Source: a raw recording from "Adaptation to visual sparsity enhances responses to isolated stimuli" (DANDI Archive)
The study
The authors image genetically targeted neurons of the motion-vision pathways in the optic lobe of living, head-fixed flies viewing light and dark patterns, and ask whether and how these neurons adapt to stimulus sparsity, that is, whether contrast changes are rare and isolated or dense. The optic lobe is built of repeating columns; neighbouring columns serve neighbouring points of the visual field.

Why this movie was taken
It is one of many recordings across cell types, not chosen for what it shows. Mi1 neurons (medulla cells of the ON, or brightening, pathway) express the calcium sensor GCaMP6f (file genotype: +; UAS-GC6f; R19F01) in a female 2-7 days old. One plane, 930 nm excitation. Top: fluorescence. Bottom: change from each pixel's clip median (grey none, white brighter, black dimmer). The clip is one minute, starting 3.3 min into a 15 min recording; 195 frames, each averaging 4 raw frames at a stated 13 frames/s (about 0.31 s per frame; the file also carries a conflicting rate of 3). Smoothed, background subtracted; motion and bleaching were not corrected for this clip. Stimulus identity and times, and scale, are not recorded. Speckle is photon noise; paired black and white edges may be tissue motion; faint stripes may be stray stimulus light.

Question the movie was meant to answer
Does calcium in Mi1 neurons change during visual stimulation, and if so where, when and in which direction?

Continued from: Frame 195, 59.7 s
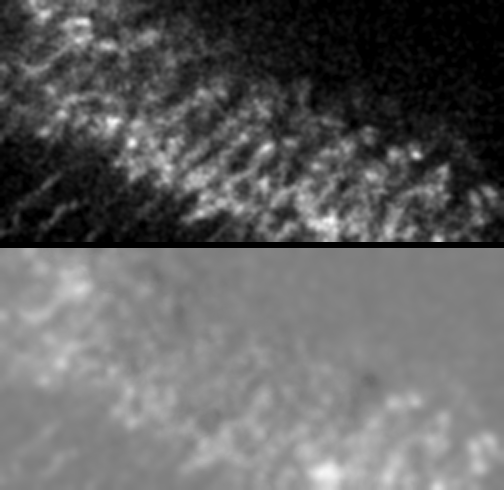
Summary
Mi1 neurons, one per column, carry brightening signals to T4. Known from other work: light hyperpolarises L1, less glutamate reaches Mi1, and Mi1 depolarises and admits calcium, which GCaMP6f reports; GABA-gated inhibition contributes too [PMC6845231]. Darkening reverses this.

Mi1 calcium fell across the band by 1.8 s and stayed low to 16 s, lowest at 15.4 s, with small rises passing repeatedly from the swelling-lined end toward the ringed arbor. From 16.6 to 32 s larger waves ran the same way, 0.6-1.2 s apart, crossing half the band in about 0.4 s; at 30.5-30.8 s a strong activation moved from the swelling end to the middle and ringed-end margin in one frame. Calcium fell to another shared low at 34.2 s. From 35.7 s activity ran the other way, ringed end first, at similar speed, and calcium settled at a level about 50% above the clip median that lasted to 59.7 s. Swings there were about half as large relative to the mean.

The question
The movie answers largely. Mi1 calcium changes, both up and down, throughout arbors and strands and most visibly along the bright margin. The clearest evidence is 16.3-17.8 s and 30.5-30.8 s: column groups rise and fall in opposite directions within one frame while their processes hold position, which bleaching or uniform depth shift cannot produce. The raised level after 36 s is probably calcium too, since arbors keep the pattern they had earlier; only about 47.7-50.2 s shows a clear, brief focus change. The shared lows are less certain, but start at one end before the other. Visual stimulation is the likely cause, because waves along the visual map that reverse direction are hard to explain otherwise, but without stimulus times the link is inferred. Strong responses after both shared lows show retained responsiveness; adaptation to sparsity cannot be tested.

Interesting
1. Waves travel from the swelling end to the ringed end before 32 s and the opposite way after about 35.7 s. This could mean that a pattern moving across the visual field reversed direction. Confidence is high for the reversal, because lags agree for slow and fast fluctuations, and moderate for its cause. Test: align to the stimulus log, or reverse the stimulus on command.

2. A narrow low strip follows the strands at 35.7 s and has filled in by 36.0 s, just as the first reversed wave crosses it. Its columns were probably waiting for the feature; surround inhibition may sharpen the edge. Confidence is moderate for the first, low for the second. Test: map single-column receptive fields with and without surrounds.

3. The level rises as direction changes, and swings then shrink relative to the mean, from nearly 20% to about 10%. This could be a brighter or denser scene, incomplete calcium clearance, indicator saturation or contrast adaptation, which Mi1 shows almost at once in other work [PMC8967382]. Confidence is high for the change, low for its cause. Test: alternate sparse and dense patterns at matched mean light, with a calcium-insensitive fluorophore to exclude focus.

